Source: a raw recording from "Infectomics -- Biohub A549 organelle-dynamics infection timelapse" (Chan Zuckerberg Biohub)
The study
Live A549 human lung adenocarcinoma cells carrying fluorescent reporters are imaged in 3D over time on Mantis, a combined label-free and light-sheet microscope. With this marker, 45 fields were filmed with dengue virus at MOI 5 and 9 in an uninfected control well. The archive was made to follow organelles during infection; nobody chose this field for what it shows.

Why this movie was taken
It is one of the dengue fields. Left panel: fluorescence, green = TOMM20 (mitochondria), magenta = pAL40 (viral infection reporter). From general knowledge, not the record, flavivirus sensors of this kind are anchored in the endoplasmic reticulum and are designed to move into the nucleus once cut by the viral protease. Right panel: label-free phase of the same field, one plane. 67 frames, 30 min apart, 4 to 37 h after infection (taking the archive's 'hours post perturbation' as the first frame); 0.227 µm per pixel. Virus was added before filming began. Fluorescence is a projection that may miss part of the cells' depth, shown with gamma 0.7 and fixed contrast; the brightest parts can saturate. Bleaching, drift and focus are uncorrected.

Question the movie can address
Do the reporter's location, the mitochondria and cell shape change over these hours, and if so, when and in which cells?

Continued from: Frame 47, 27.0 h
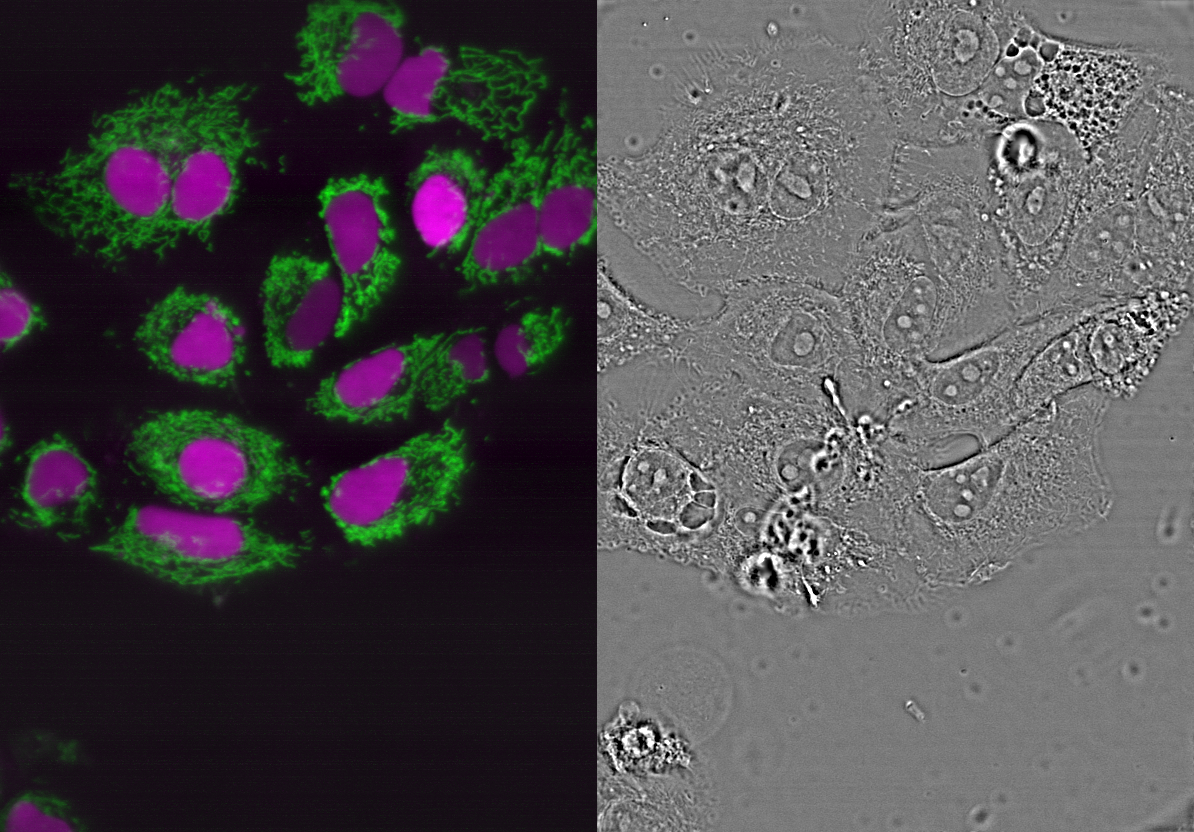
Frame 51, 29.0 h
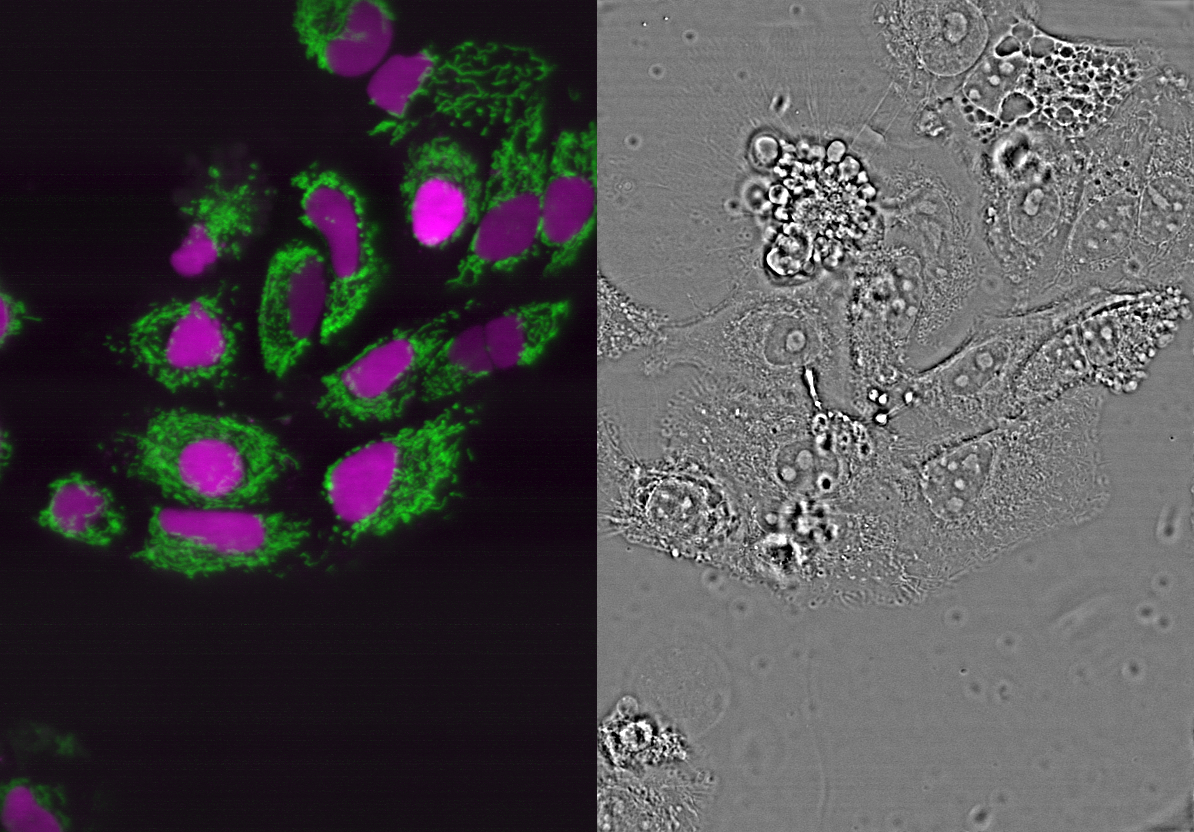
The multinucleate cell dies within one 30-min interval. At 28.5 h it is still spread, with two smooth pAL40-filled nuclei and long mitochondria. By 29.0 h it is a heavily blebbed mass, with retraction fibres marking its former footprint. Its TOMM20 has collapsed into short fragments, and pAL40 is concentrated in one small body at its edge, with only a faint haze in the blebs. Apoptotic contraction with nuclear condensation is likely; the second nucleus may have lost its reporter or lie outside the imaged depth. Network collapse therefore accompanies death rather than visibly preceding it. A viral cause is plausible, but abnormal ploidy or other stress could contribute.

In the vacuolating upper-right cell, the clear compartments enlarge, perhaps by fusion or swelling, while mitochondria remain filamentous between them. The contracted left cell largely loses its clear compartments by 29.0 h without dying, so they were reversible. The dim-nucleus cell still has little nuclear reporter.

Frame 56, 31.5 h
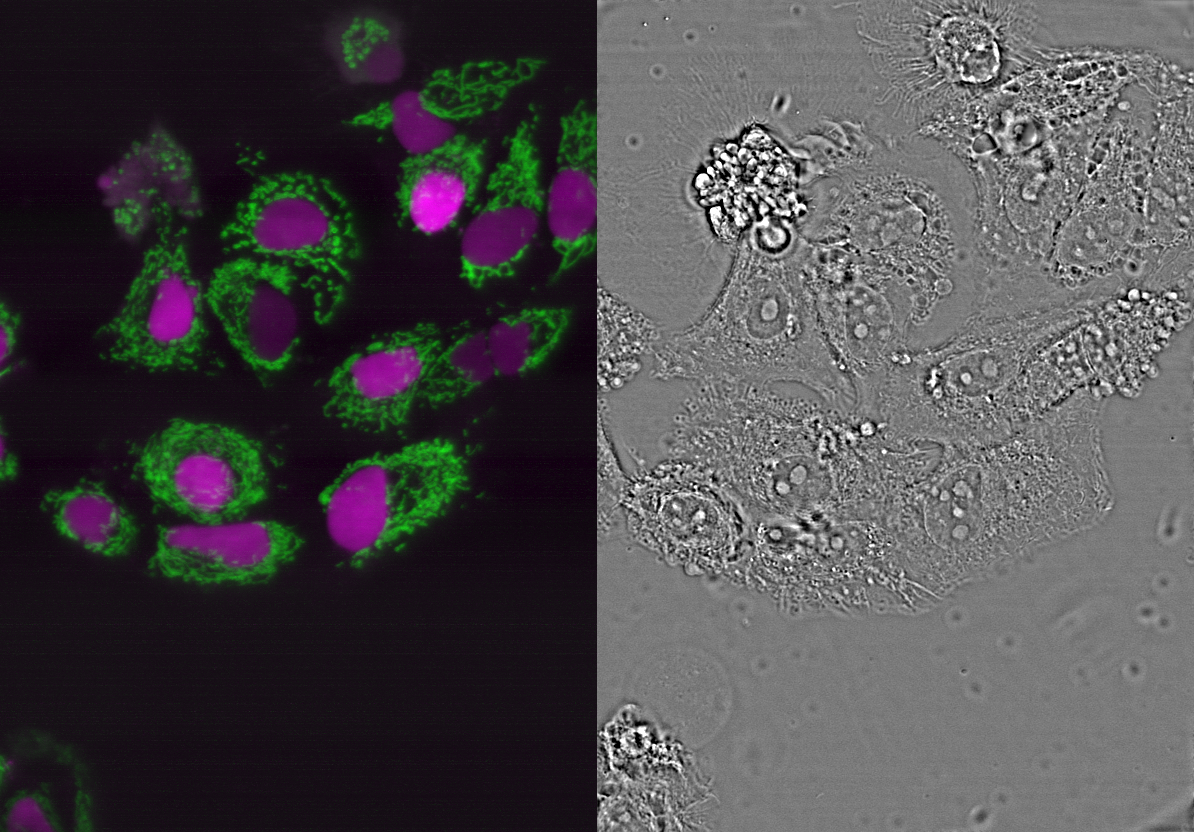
The vacuolating upper-right cell partly recovers. Its clear compartments shrink from about 30.0-30.5 h, leaving a few flattened ones along its outer edge at 31.0-31.5 h, while the nucleus keeps pAL40 and the mitochondria stay long, now running as cords and loops. Reversible swelling of endolysosomes or ER therefore fits better than terminal, virus-driven vacuolation. Smaller compartments also dot the cell on its right at 31.0-31.5 h, so this swelling is not unique to one cell.

Its neighbour at the upper edge, one of the first cells with nuclear pAL40, contracts abruptly between 30.5 and 31.0 h. It leaves radiating retraction fibres, gathers its mitochondria to one side, and spills a faint pAL40 haze around a smaller, dimmer nuclear body. It has not divided by 31.5 h, so early death or mitotic rounding remains possible.

The dead multinucleate cell loses its concentrated pAL40 body by 29.5 h and becomes a compact sphere by 30.0 h, with diffuse reporter and scattered TOMM20 puncta, probably because the nuclear barrier failed.

In the lower cluster, one bright nucleus has lost about half its peak reporter signal since 24 h while others hold steady, so nuclear pAL40 can fall in a living cell, through turnover, export or reduced synthesis. In the mid-field, a bent nucleus rounds as the cell broadens, the first clear compartments appear beside it, and its mitochondria become shorter and more separate by 31.5 h; fission or spreading could explain this.

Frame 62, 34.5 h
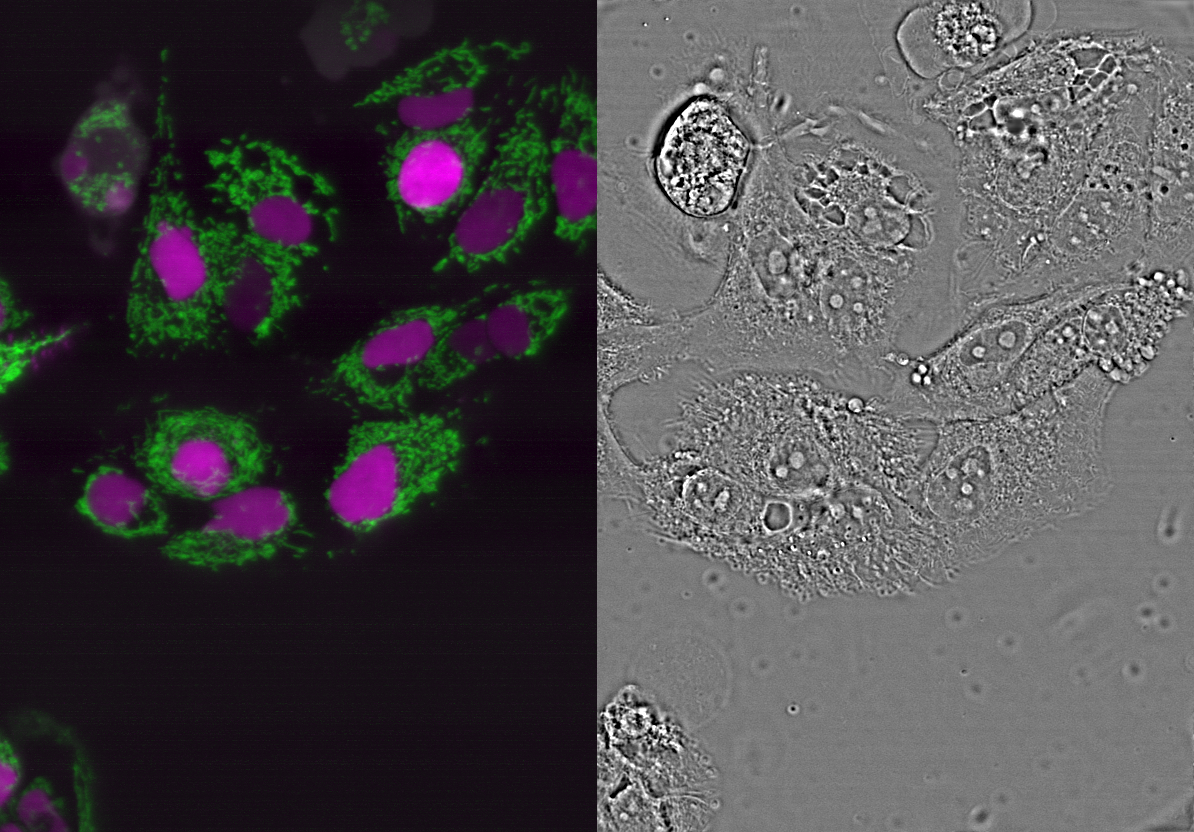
The contracted upper-edge cell was dying, not entering mitosis. It never divides. Its retraction fibres disappear, its pAL40 and TOMM20 fade, and by 34.0-34.5 h a granular remnant sits inside a thin-walled balloon. That suggests late membrane failure and swelling, and although it was among the first cells with nuclear pAL40, a viral cause remains unproven.

The mid-field cell beside the multinucleate remnant now vacuolates fully. Clear compartments crowd its nucleus from 32.0 h and the nucleus becomes more compact. Its mitochondria, short and separate at 31.5 h, bend into cords and loops around the spaces, so displacement fits better than progressive fission. In the upper-right cell, the residual compartments enlarge again, visibly by 33.0 h and strongly by 34.5 h, so its swelling waxes and wanes. Swollen ER or endolysosomes remain possible in both.

The multinucleate remnant loses its blebs and becomes smooth-edged, probably by swelling. Its living neighbour extends a long mitochondria-bearing process past it, so a pAL40-filled nucleus still permits active remodelling. A TOMM20-bright cell edge also moves in at the left margin from about 33 h. Most other networks remain filamentous.

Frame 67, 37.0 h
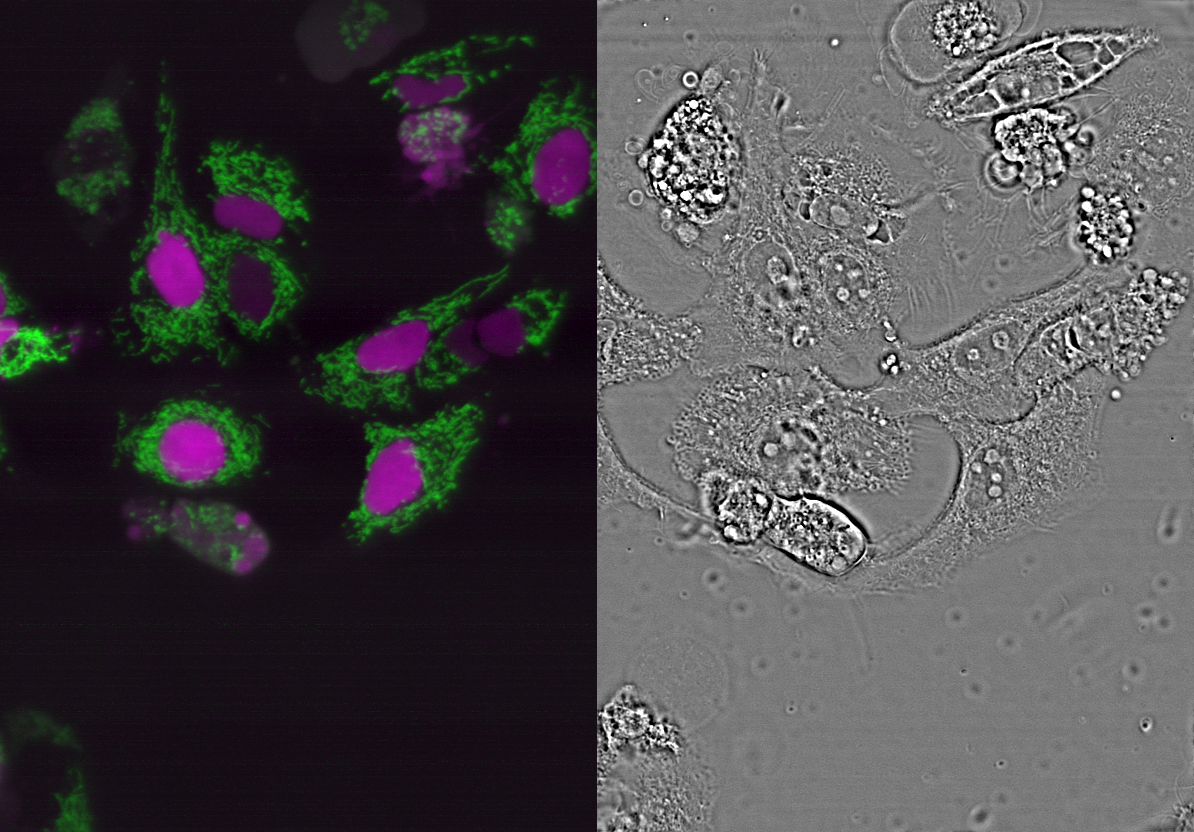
Cell death accelerates: four reporter-positive cells collapse within about an hour. By 35.0 h the upper-right cell with the brightest, rounded nucleus loses its nuclear pAL40, and by 35.5 h it is a blebbed body with punctate TOMM20. The left lower-cluster cell collapses at the same time. Its inner neighbour and a dimmer upper-right cell follow by 36.0 h. Contraction, blebbing and small pAL40 bodies suggest apoptosis with nuclear breakdown. Dengue can kill A549 cells on this timescale. Uninfected wells filmed the same way show few deaths, so imaging stress alone is unlikely, though signals from dying neighbours could contribute.

Filamentous mitochondria in the preceding frames again place network collapse at death. The reporter gives no consistent warning: the brightest nucleus holds its signal until it dies, whereas the inner neighbour's had already fallen by half. Equally bright cells survive, and so does the dim-nucleus cell.

The mid-field vacuoles largely resolve and its mitochondria spread out again, while the upper-right cell narrows and keeps its vacuoles. The multinucleate remnant blebs again, becomes granular and loses its pAL40 haze, probably through late membrane rupture.

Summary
Dengue copies its RNA on ER membranes, where its protease should free pAL40 to enter the nucleus. At 4 h, A549 cells are mostly spread, with dim nuclei, cytoplasmic pAL40 puncta and filamentous mitochondria. Nuclear reporter rises in some cells from about 7.5 h, is clear in many by 10 h, and is strong in much of the lower cluster by 16 h, at cell-specific rates, while the cytoplasmic pool shrinks. After about 24 h it falls by half in one lower-cluster nucleus but holds in others. Reporter-positive cells still divide (12-13 h, 17-18 h, 19.5-20 h): pAL40 leaves the nucleus at mitosis and returns within about an hour, probably by re-import. Deaths are scattered at first (12.5, 20 and two around 22 h), then include the multinucleate cell (29 h), an upper-edge cell (31 h) and four cells around 35-36 h. Dying cells contract and usually bleb; some later swell into thin-walled balloons, suggesting membrane rupture. Mitochondria rearrange during division, migration and vacuolation, but most living cells keep filamentous networks to 37 h.

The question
Largely yes for the reporter: compare 4.0, 10.0, 16.0 and 27.0 h. The nucleus-to-cytoplasm ratio goes from about 0.4 at 4 h to above 2 at 10 h and about 4 at 11.5 h in the cells that could be measured. In uninfected fields it stays near half, and other dengue wells rise like this one, so the shift is virus-dependent and leakage is unlikely; that it is protease cleavage rests on the sensor's presumed design. Mitochondria change position and density; obvious network collapse coincides with death (28.5-29.0 h; 34.5-36.0 h) rather than visibly preceding it, although dengue protease can impair mitochondrial fusion in A549 cells [PMC4696832]. The overall dimming of TOMM20 is as large in uninfected cells, so it is probably bleaching. Cell shape changes through mitosis, migration, vacuolation and death. Uninfected fields show many divisions, few deaths and no such vacuolation, so death and vacuolation are probably linked to infection, though they come from one well. Reporter level does not predict fate: bright cells both die and survive. The dark-nucleus cell that dies at 22 h hardly expressed the reporter, so it tests nothing.

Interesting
First, the multinucleate cell loses most of its refractile bodies between 4 and 13 h, before it dies. If they are lipid droplets, this could be the lipophagy that dengue is known to induce elsewhere [PMC3185800]. Confidence is moderate for the loss and low for the cause, because only one plane is shown. A lipid dye, 3D phase and autophagy or lipase inhibitors in infected and mock cells would test it.

Second, vacuolation is reversible: mid-field compartments build up from about 32 h and largely resolve by 37 h, and the upper-right cell's appear at 26 h, shrink by 31 h and enlarge again by 34.5 h. A cell in another dengue well vacuolates at 27-29 h and clears by 32 h. This could be transient ER or endolysosomal swelling. Confidence is high for the reversal, moderate for a link to infection, low for the compartment. ER and LAMP1 markers would identify it.

Third, a binucleate cell apparently divides three ways at 8.5 h, probably on a tripolar spindle, producing aneuploid daughters. Confidence is fairly high for the three-way split, moderate for the spindle. Centrosome and chromosome labels, with mock controls, would test it.

